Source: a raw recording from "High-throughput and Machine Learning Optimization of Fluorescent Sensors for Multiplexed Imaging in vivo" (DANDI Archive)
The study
A project to optimize genetically encoded calcium indicators, asking how well they report neuronal activity in living mice. Neurons in primary visual cortex express one green (eGCaMP2+ or jGCaMP7s) or red (jRGECO1a or jRCaMP1b) sensor. Several fields and depths per mouse were filmed by two-photon microscopy, during spontaneous activity (green) or drifting gratings (red).

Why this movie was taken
It is one recording of that collection, not chosen for what it shows, so it may be uneventful. Mouse G05 (P90, sex unknown), site 1, field 1, 100 µm deep; neurons express jGCaMP7s (AAV9 in the file label), brighter when calcium rises. No visual stimulus; whether the mouse was awake is not stated. Left: fluorescence, gray, fixed contrast. Right: same field, dF/F against each pixel's 25th percentile in this clip, black -12.7% to white +93.5%, smoothed, dim pixels damped; its fine flicker is noise. The clip is 59.6 s, 150 frames 0.4 s apart, each averaging 12 raw frames (30 Hz), so faster changes are blurred. It is an excerpt (raw frames 6973-8772 of 9640). Single plane; no motion or bleaching correction; scale not recorded; view may be rotated or mirrored.

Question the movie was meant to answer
Does jGCaMP7s fluorescence change during spontaneous activity, and if so where, when and in what pattern?

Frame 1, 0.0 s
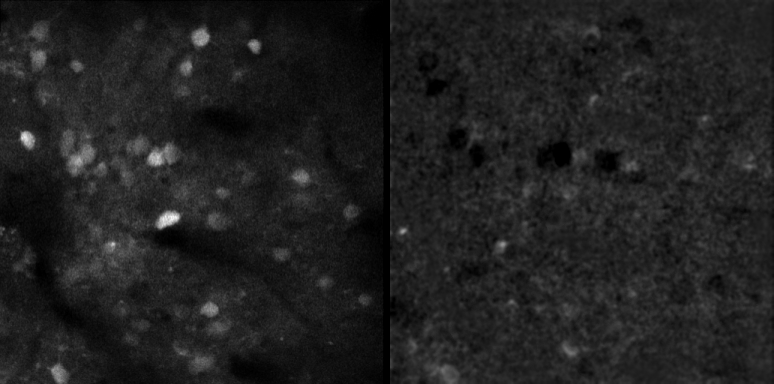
These are superficial neurons of mouse visual cortex, probably around the layer 1/2 border given the 100 µm depth, expressing jGCaMP7s. Their somata stand out against a dim haze of neuropil (the tangle of dendrites and axons), and the unlabelled bands and gaps between them are most likely blood vessels. When a neuron fires, voltage-gated channels admit calcium; calmodulin in the sensor binds it and grips its target peptide, and the attached GFP brightens. Pumps and buffers then clear the calcium. In other work jGCaMP7s is sensitive but slow to decay, so bursts leave signals lasting a second or more. With no stimulus, the recording asks which cells fire on their own, when, and whether together.

At this moment the population is mostly quiet. Only a few small spots and faint somata sit modestly above baseline, suggesting weak or fading calcium signals. Several somata, including one of a tightly apposed pair and members of a nearby cluster, are instead well below their own 25th percentile. Their calcium is probably lower now than for most of the clip, so they are candidates for later activity, although slow drift or tissue movement could also contribute. Resting brightness differs greatly between cells, but it mixes sensor expression with calcium and does not rank their activity.

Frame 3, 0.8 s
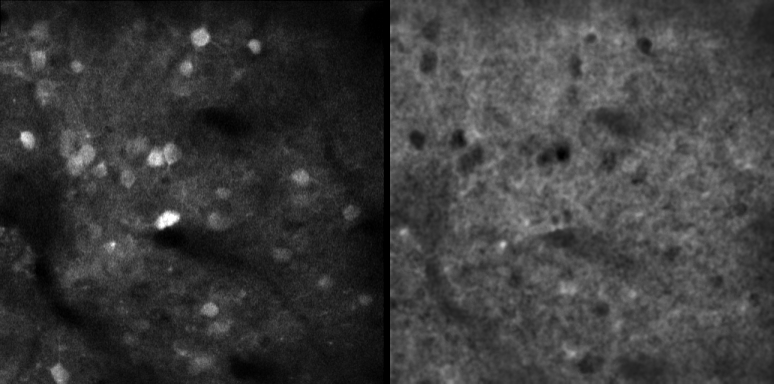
The neuropil across the whole field has just taken up calcium together. At 0.4 s it was still near baseline, and by 0.8 s it is raised by roughly 20%. No travelling front is resolved, so any spread across the field took less than about 0.4 s. Vessels and many somata stay as dark gaps in the raised haze. A stronger laser would have lifted the somata by the same fraction, so this is probably a real neuropil signal.

Such haze sums countless dendrites and axons too fine to resolve. The likely cause is a synchronous volley of local and long-range input, opening calcium channels in axon terminals and dendrites. In other work on anaesthetized mice, neuropil calcium closely follows the local field potential and its up states [PMC9950142], but the animal's state is unknown here. Most somata show no matching rise, including the tightly apposed pair, which remains lowest. They may have fired little, or their calcium may lag behind. The somata stay in register, so sideways movement is unlikely to explain the bright rim along one vessel, which may be a neurite or denser neuropil.

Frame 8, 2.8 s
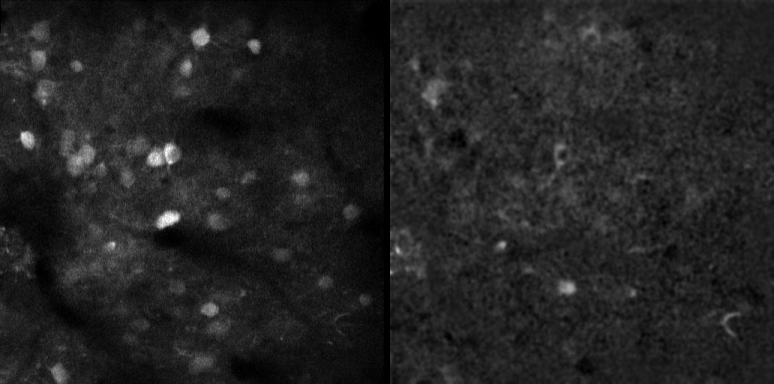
The neuropil calcium peaks at 1.2 s, at about 34% above baseline and strongest in the upper left of the field. It then falls everywhere to near baseline by 2.8 s, so the volley was probably brief: this decay is within what jGCaMP7s kinetics and calcium clearance could produce after input stops.

A sparse set of neurons joined in. By 1.2 s calcium rises in a soma in the upper left cluster, in a small soma below the central vessel, and in one member of the tightly apposed pair. These signals outlast the haze, suggesting that these cells spiked rather than merely sat in bright neuropil. The earlier suggestion that the pair stayed silent therefore holds for only one of them. The responder brightens as a cytoplasmic rim with a process below, while its centre stays low, probably the nucleus, from which this sensor is largely excluded. A curved filament near the lower right edge appears at 1.6 s and persists, perhaps a dendrite or the rim of a soma. Most somata show no clear rise.

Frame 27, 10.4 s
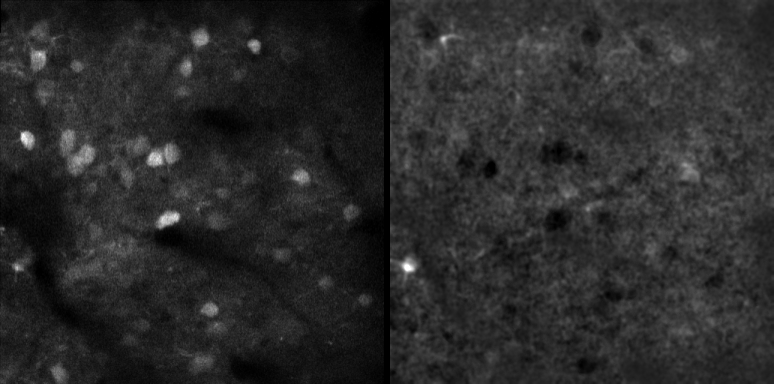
The network falls briefly quiet, then fires a second shared volley and resumes sparse, staggered activity. Cells recruited by the first volley lose calcium over several seconds: the responding member of the tight pair fades and is below its own baseline by 8.0 s. The curved filament is nearly gone by 6.4 s.

At 5.2 s the whole neuropil dips below baseline, then climbs from 6.0 s to a peak of nearly 20% at 7.2 s, falls by 9.2 s and rises modestly again by 10.4 s. Large somata stand slightly above the haze in the dip but appear as dark gaps when it rises, so a uniform laser change alone cannot explain this. Shared synaptic input probably waxes and wanes, the dip being a lull.

Different neurons now join in. A lower-right soma lights sharply at 6.8 s and fades after 8.0 s; a left-side soma rises and falls around 7.2 s; and a soma right of centre rises by 8.0 s and holds its calcium through 10.0 s. A small body with radiating processes beside the left vessel climbs from 7.2 s and is strongly active by 8.4 to 9.2 s, perhaps a neuron with its dendrites, though glia cannot be excluded. Short process-like segments also brighten locally, possibly dendrites.

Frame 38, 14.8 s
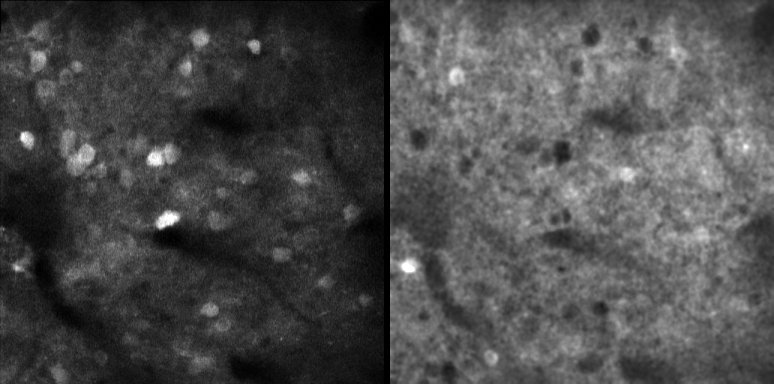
The network fires two more shared volleys separated by a lull, like the first one at 0.8 to 1.2 s. The neuropil is clearly raised at 11.2 s, decays to near baseline by 12.8 s and sinks further by 14.0 s. It then jumps across the whole field by 14.8 s, again too fast to show a direction. Synchronous input arriving in irregular bouts, seconds apart, probably drives this.

One neuron in the lower right is recruited around the first of these volleys. Its cytoplasm brightens as a ring around a low nucleus, clearest at 12.0 s, with a row of spots beside it that may be a beaded dendrite or axon crossing the plane. It fades over several seconds, outlasting the haze. At 14.8 s a soma in the upper left cluster and a small soma right of centre rise above the haze, while one member of the tight pair stays low.

The body beside the left vessel remains bright throughout, suggesting sustained firing, or a slow glial signal.

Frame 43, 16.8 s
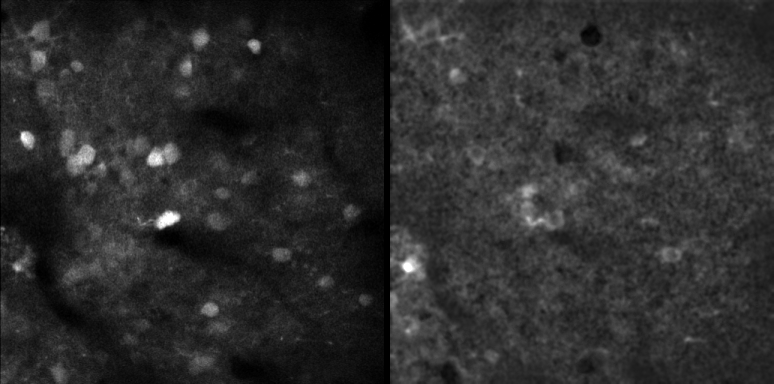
The volley is ending across the network while activity narrows to a few cells and processes. Neuropil calcium falls from 14.8 to 15.6 s, holds or recovers slightly until 16.4 s, then drops close to baseline by 16.8 s. A weaker second bout of input probably interrupted the decay.

Different structures take up calcium at different times. Branched processes in the upper left corner stand out from 15.2 s and persist, probably dendrites of the neuron there. The lower-right soma recruited around 11.2 to 12 s again stands out as a cytoplasmic ring from 15.6 s: it still held some calcium and may have added more by spiking in this volley. By 16.4 s a winding process beside the very bright soma above the central vessel brightens sharply, with a diffuse patch nearby. It could be a dendrite or axon of that cell, though a glial process cannot be excluded.

The soma right of centre fades. The body beside the left vessel stays active, and its surrounding arbor now also stands out. One soma near the top remains below baseline, so recruitment stays selective.

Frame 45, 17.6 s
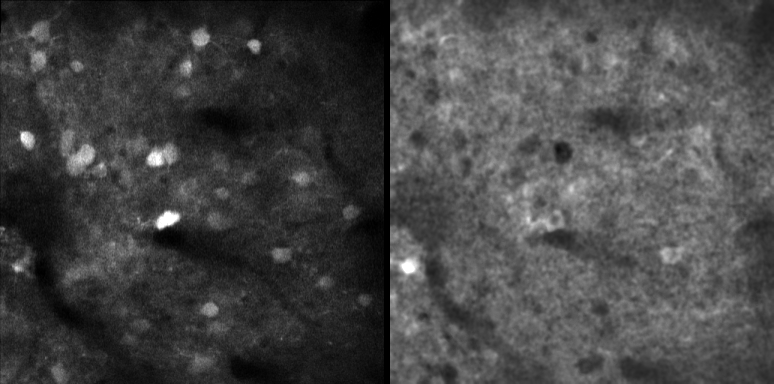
The network fires another shared volley after a short lull. Neuropil calcium is still near baseline at 17.2 s, then jumps across the whole field by 17.6 s, less than 3 s after the last such jump. The rise again fits within one 0.4 s step, so no direction can be read. Vessels stay dark because they contain no sensor.

The soma near the top that had stayed below baseline now joins in. Its cytoplasm rises to about the level of the haze, leaving only a small low centre, probably the nucleus, and a thin process beside it becomes visible. It probably spiked with the volley, though some surrounding neuropil signal may be mixed in. One member of the tight pair remains low, so recruitment is still selective.

The winding process joins the raised rim of the very bright soma, making a neurite of that cell more likely. That signal, the lower-right soma and the body beside the left vessel all predate this volley and persist through it.

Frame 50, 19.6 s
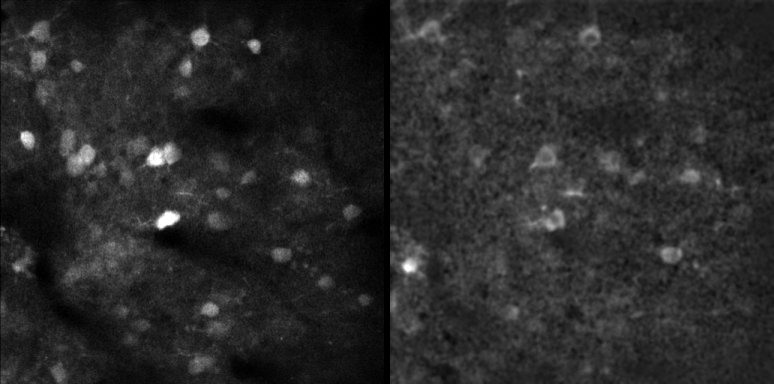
The shared volley crests and ends, leaving calcium raised in a sparse set of neurons. Neuropil calcium peaks at 18.0 s and falls everywhere to near baseline by 19.6 s, a decay similar to the first volley's, again suggesting a brief burst of input.

Recruitment is staggered. By 18.4 s a soma right of centre and the branched neuron in the upper left corner stand out. In the tight pair, the member that had stayed low rises to haze level between 18.0 and 18.8 s, while its neighbour becomes a distinct triangular cytoplasmic ring with a process at one corner. Both probably spiked late in the volley, though the first rise is modest. The soma near the top keeps its ring after the haze falls, supporting real spiking over neuropil contamination.

A short process below the pair brightens only at 19.2 s, as the haze is falling: probably a separately active dendrite or axon. The lower-right soma and the body beside the left vessel remain active.

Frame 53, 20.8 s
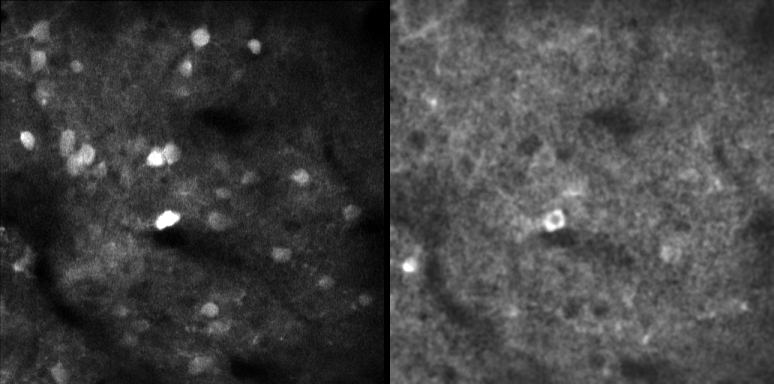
The network drops into a brief lull and then fires another shared volley. Neuropil calcium sinks to near baseline at 20.0 s, edges up at 20.4 s and jumps across the whole field by 20.8 s. This is about 3 s after the last jump, as that one was after its predecessor. The input may be loosely rhythmic, but the spacing is too sparsely sampled to be sure.

The very bright soma above the central vessel responds most strongly. Its cytoplasmic ring, around a low nucleus, was already raised by the previous volley and had held its calcium through the lull; it steps up further by 20.8 s, well above the haze, probably a fresh burst of spikes. The winding process beside it has mostly faded by 20.4 s, which weakens the idea that it belongs to this cell, although a neurite can follow its own time course.

Earlier recruits lose calcium during the lull: the triangular ring, the soma near the top and the lower-right soma all decline by 20.4 s and then stand out less in the rising haze. The triangular cell's partner is again a dark gap, so it has not joined this volley so far.

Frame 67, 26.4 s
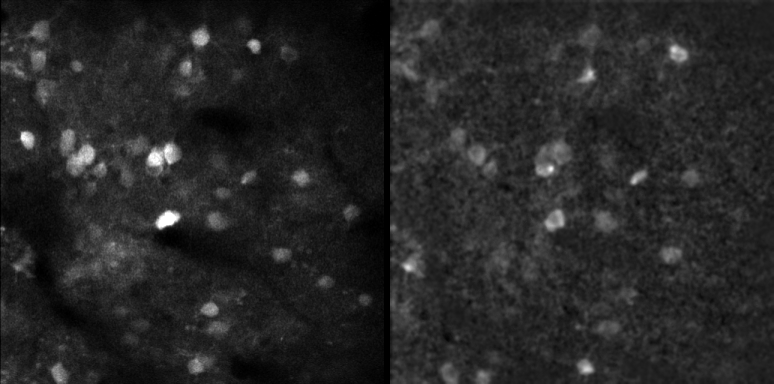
The network fires two more shared volleys while recruitment widens to many more somata. Neuropil calcium falls by 21.6 s, peaks again at 22.4 s and declines unevenly to 24.4 s; it is raised once more at 25.6 s and near baseline by 26.4 s. The input thus keeps recurring every 2 to 3 s or so, without strict rhythm.

Cells join in sequence. Left-cluster members stand out from 21.2 to 21.6 s, and the lower-right soma near the central vessel, already active in earlier volleys, brightens afresh as a ring at 22.4 s, probably with new spikes. Both tight-pair members rise by 23.6 s, as does a small elongated cell to their right. By 25.6 s three sources appear: a dark-centred ring near the top right, from a cell barely visible before; a crescent-shaped body near the top; and a third soma tucked beneath the pair. All outlast the haze, so spiking is likely.

At 26.4 s several other somata appear as filled discs, perhaps lingering calcium, though a slight focus shift could contribute. The very bright soma's signal declines slowly, and the body beside the left vessel is also weakening.

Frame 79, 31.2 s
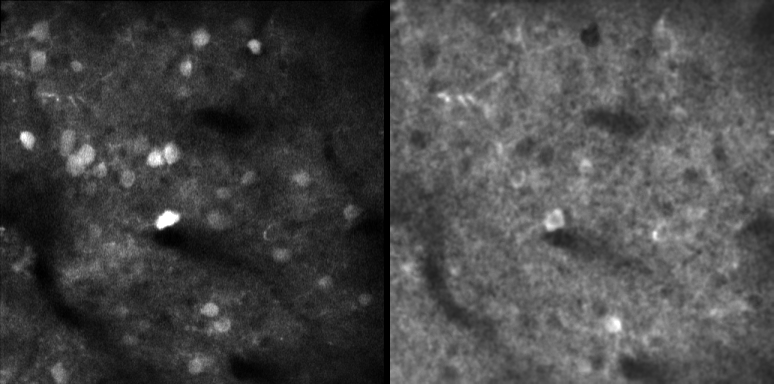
The network passes through its longest lull so far, then fires a strong shared volley. Neuropil calcium sinks below baseline by 28.0 s and stays there through 29.6 s, probably because synaptic input pauses. It rises moderately across the whole field at 30.4 s and far more by 31.2 s, so this volley builds over at least two steps.

During the lull, earlier recruits lose calcium gradually: the top-right ring, the small elongated cell and the tight pair all dim. That favours lingering calcium for the filled discs seen at 26.4 s. Still, many somata turn into dark gaps just as fine processes appear, so a focus shift may contribute.

With the volley, a round lower-central soma lights up, and the very bright soma regains its cytoplasmic ring, suggesting fresh spikes. A row of short segments in the upper left also brightens, perhaps stretches of a dendrite or axon. The soma near the top stays close to its own baseline and shows as a dark gap in the raised haze, so recruitment remains selective.

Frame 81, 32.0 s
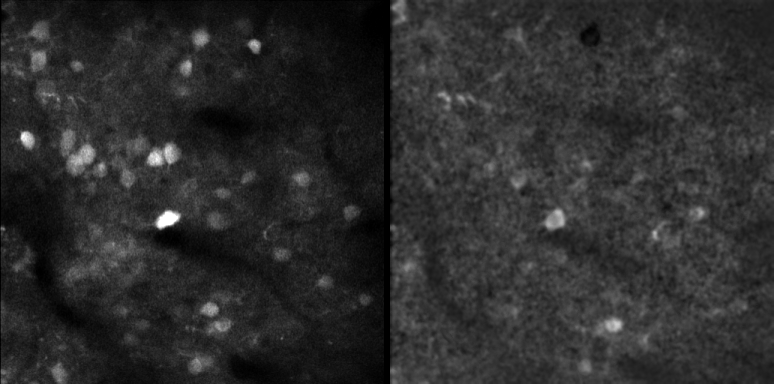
The volley ends across the network, leaving calcium in a few cells and processes. Neuropil calcium drops in two steps, at 31.6 and 32.0 s, until it is only slightly above baseline, so synchronous input probably stopped soon after 31.2 s. Many somata that were dark gaps in the haze now blend into it, suggesting that they simply did not join the volley.

The very bright soma and the round lower-central soma hold their calcium as the haze falls, supporting spiking; the latter also has a raised process at one side. A soma right of centre, scarcely visible at rest, joins at 31.6 s and persists, so recruitment again trails the input. Nearby, a bright spot extends into an arc. This is a second curved filament, closer to the centre than the one near the lower right edge in the first volley. It is more likely a neurite, though it could be a soma's rim.

The soma near the top now has a dark ring around a paler centre: its cytoplasm is low in calcium, while its nucleus, with little sensor, changes less.

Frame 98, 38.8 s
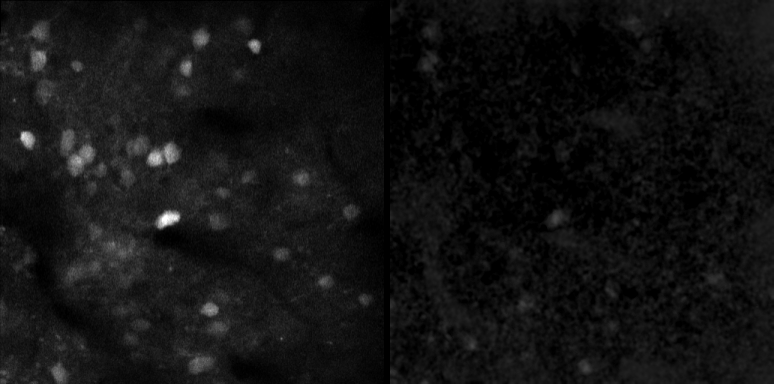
The network stays mostly quiet, with only weak partial rises, and then drops into its deepest lull so far. Neuropil calcium is below baseline around 34.0 s, then flickers up at 34.8, 36.4 and 37.6 s by less than 10%, returning to near baseline between these rises, before falling well below baseline by 38.8 s. These are small beside the earlier volleys of 20 to 40%, so synchronous input was probably weak and brief, and then stopped. Because jGCaMP7s decays slowly, so steep a fall within 1.2 s may include a focus or illumination change.

Earlier recruits clear calcium at their own pace. The more central curved filament is nearly gone by 34.4 s. The round lower-central soma fades too, but regains a little calcium with the weak rise at 36.4 s, and is nearly clear by 38.8 s. The very bright soma declines steadily, with no sign of a new burst, yet still stands out at 38.8 s. Upper-left cluster somata rise around 35.2 s and two remain faintly visible in the lull. One tight-pair member and a cell beside the pair are dark gaps at 37.6 s, and the soma near the top stays low throughout, so recruitment remains sparse.

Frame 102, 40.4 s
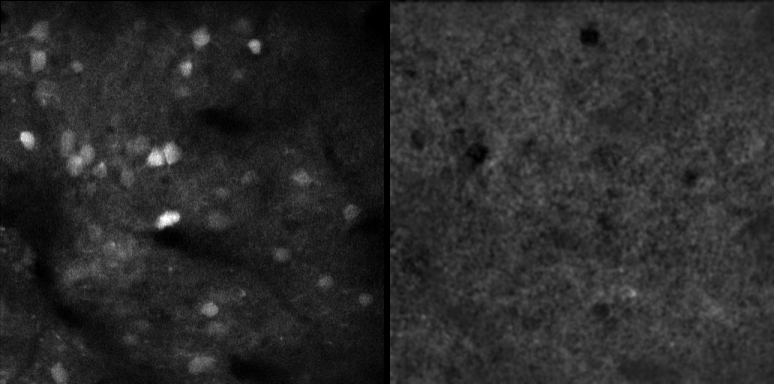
The network ends its deep lull with a weak shared rise. Neuropil calcium stays well below baseline through 39.2 s, its lowest point, starts to recover at 39.6 s, reaches about baseline at 40.0 s and is raised across the field by about 9% at 40.4 s, with no visible travelling front. Some synchronous input has probably resumed, but this level is well short of the earlier strong volleys.

Somatic recruitment is minimal so far. The soma near the top, one in the left cluster, one right of centre and the lower-central soma are dark gaps in the rising haze, so a laser change alone cannot explain the rise. Some look dimmer in raw fluorescence too, so a slight focus shift may add to their low calcium. One member of the tight pair, a gap at 40.0 s, rises to near haze level by 40.4 s, perhaps only through surrounding neuropil. The very bright soma merges into the haze, with no fresh burst. A small spot beside the lower-central soma brightens locally, probably a neurite.

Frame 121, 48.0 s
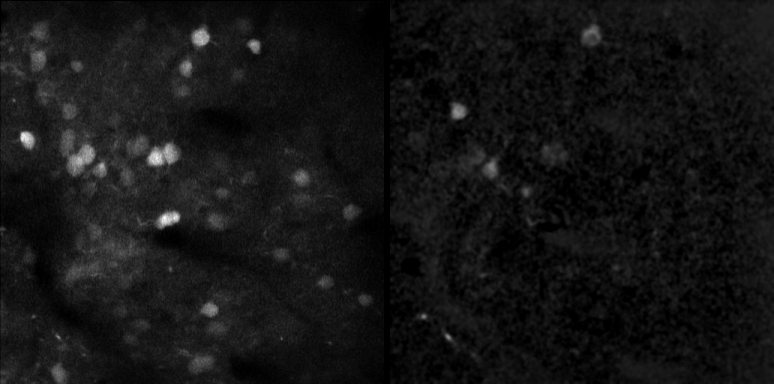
The network completes a sustained shared volley, its first clear one since 31.2 s, then falls into another deep lull. The weak rise of 40.4 s slips back, and neuropil calcium is still low at 41.6 s. It then jumps across the whole field at 42.0 s, peaks near 25% at 42.4 s, stays high to 44.0 s and is near baseline by 45.6 s. A brief, weaker rise follows at 46.4 s before calcium sinks well below baseline by 48.0 s. Synchronous input probably lasted longer than in the brief first volley, though at a lower peak, and then ceased.

Recruitment is again staggered. The more central curved filament, active in the 31.2 s volley, flares at 41.6 s, before the surge, and fades by 46.8 s, so this neurite (or soma rim) probably has its own input. A left-side soma barely visible at rest is strongly active from 42.0 s and peaks around 44 to 45 s, while the cell just below it stays low. The soma near the top and one in the left cluster, both earlier dark gaps, become cytoplasmic rings that outlast the haze. They were therefore probably silent, not just out of focus. A triangular neighbour persists too, and a small spot peaks at 46.4 s with the weak second rise. By 48.0 s most are clearing calcium.

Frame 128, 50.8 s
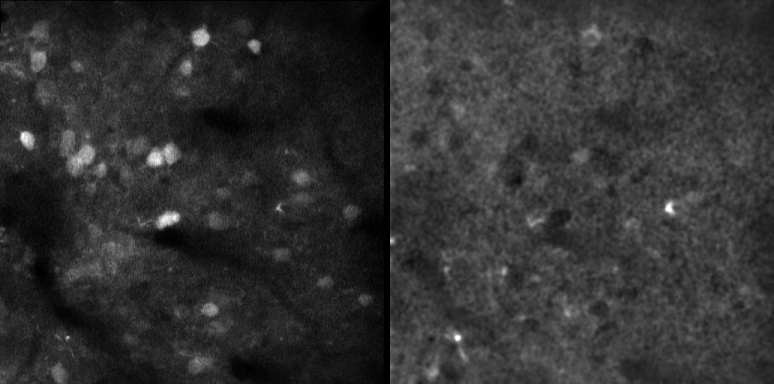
The network recovers from its deep lull and starts another shared volley, a modest one of about 14% by 50.8 s. Neuropil calcium climbs part-way by 49.6 s, slips back at 50.0 s, then rises across the whole field at 50.4 s and further at 50.8 s. A weak bout of input probably preceded the stronger one.

Some cells and neurites act before the shared rise. A soma right of centre brightens from 48.4 s, peaks near 48.8 s and fades, so it probably spiked on its own input; a small cell immediately beside the tight pair, not the elongated cell active around 26 s, joins by 49.6 s. Branching segments left of centre and a spot with a tail in the lower left flare at 50.0 s. At 50.8 s a forked process right of centre lights abruptly, perhaps a dendritic branch point, although a focus shift or a glial process remains possible.

The left-side soma keeps clearing calcium. The very bright soma is a dark gap in the haze while the winding process beside it stays raised, which further weakens the idea that they are one cell.

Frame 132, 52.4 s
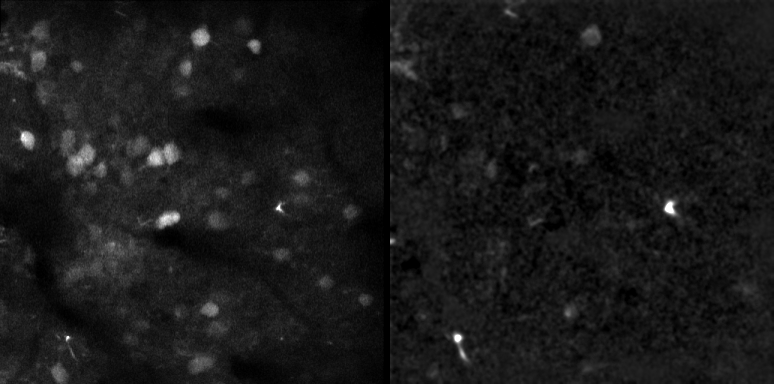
The shared volley ends, while calcium stays raised or keeps rising in a few processes and cells. Neuropil calcium eases by 51.2 s, holds through 51.6 s, then drops across the whole field by 52.0 s and lies at or slightly below baseline by 52.4 s. A weak second bout of input probably delayed the fall.

The forked process right of centre brightens further by 51.2 s and stays intense while the haze collapses. Nearby somata keep their outlines, so a local calcium rise is more likely than focus shift alone, but a glial process cannot be excluded. The lower-left spot and its tail also strengthen, consistent with a neurite. Processes in the upper left corner and at the top edge emerge together at 51.6 s and persist, probably recruited late, although slight movement could contribute.

The soma near the top keeps its cytoplasmic ring after the haze falls, so it probably spiked. The small cell immediately beside the tight pair has lost most of its calcium by 52.4 s.

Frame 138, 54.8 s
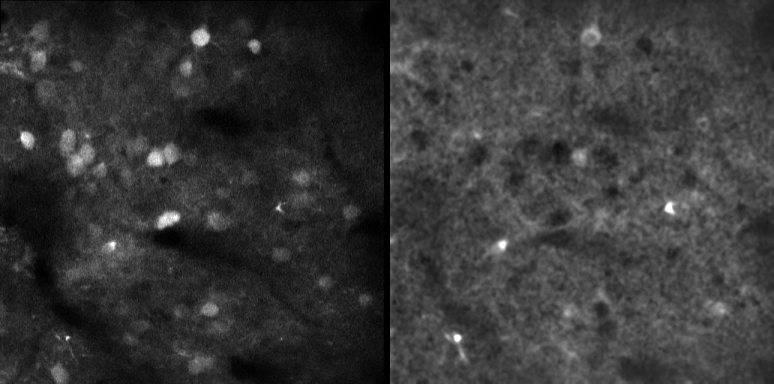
The network starts another shared volley, about 4 s after the previous rise at 50.4 to 50.8 s. Neuropil calcium dips a little further by 52.8 s, edges up at 53.2 to 53.6 s, slips back at 54.0 s, then climbs across the whole field at 54.4 and 54.8 s. As before the last volley, a weak bout of input probably preceded the main one.

The compact source in the bright neuropil left of the central vessel, which was also active at the start of the clip, brightens at 53.6 s, survives the slip and becomes intense by 54.8 s. It is probably a small neurite or cell body with partly independent input, although glia cannot be excluded. The small cell immediately beside the tight pair rises again from about 53.2 s, and another lower-right soma joins at 54.8 s.

The forked process and the lower-left spot hold their calcium, suggesting sustained local activity. The soma near the top keeps its ring, whereas the very bright soma, the round lower-central soma and one tight-pair member remain dark gaps, so recruitment stays selective.

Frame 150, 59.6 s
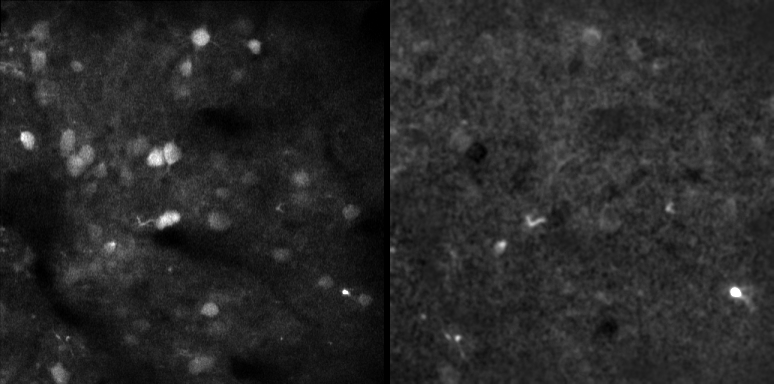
The network completes one shared volley, fires a short second one and ends the clip near baseline. Neuropil calcium peaks around 56.0 s, falls near baseline by 57.2 s, is raised across the whole field at 58.0 s and has collapsed by 58.8 s, so synchronous input was probably brief and still recurring every few seconds.

Individual neurites follow their own timing. The winding process beside the very bright soma flares by 56.4 s, as the haze falls, then fades slowly while that soma shows no burst; it may well belong to another cell. A compact spot in the lower right, absent at 58.0 s, is intense by 58.4 s and has a tail at 59.6 s, suggesting a neurite with strong local calcium entry, although glia cannot be excluded. The forked process and lower-left spot gradually clear calcium.

A soma right of the central vessel outlasts the first volley, probably after spiking, whereas one left-cluster soma ends well below the surrounding haze. Spontaneous activity thus combines field-wide volleys with sparse, staggered recruitment.

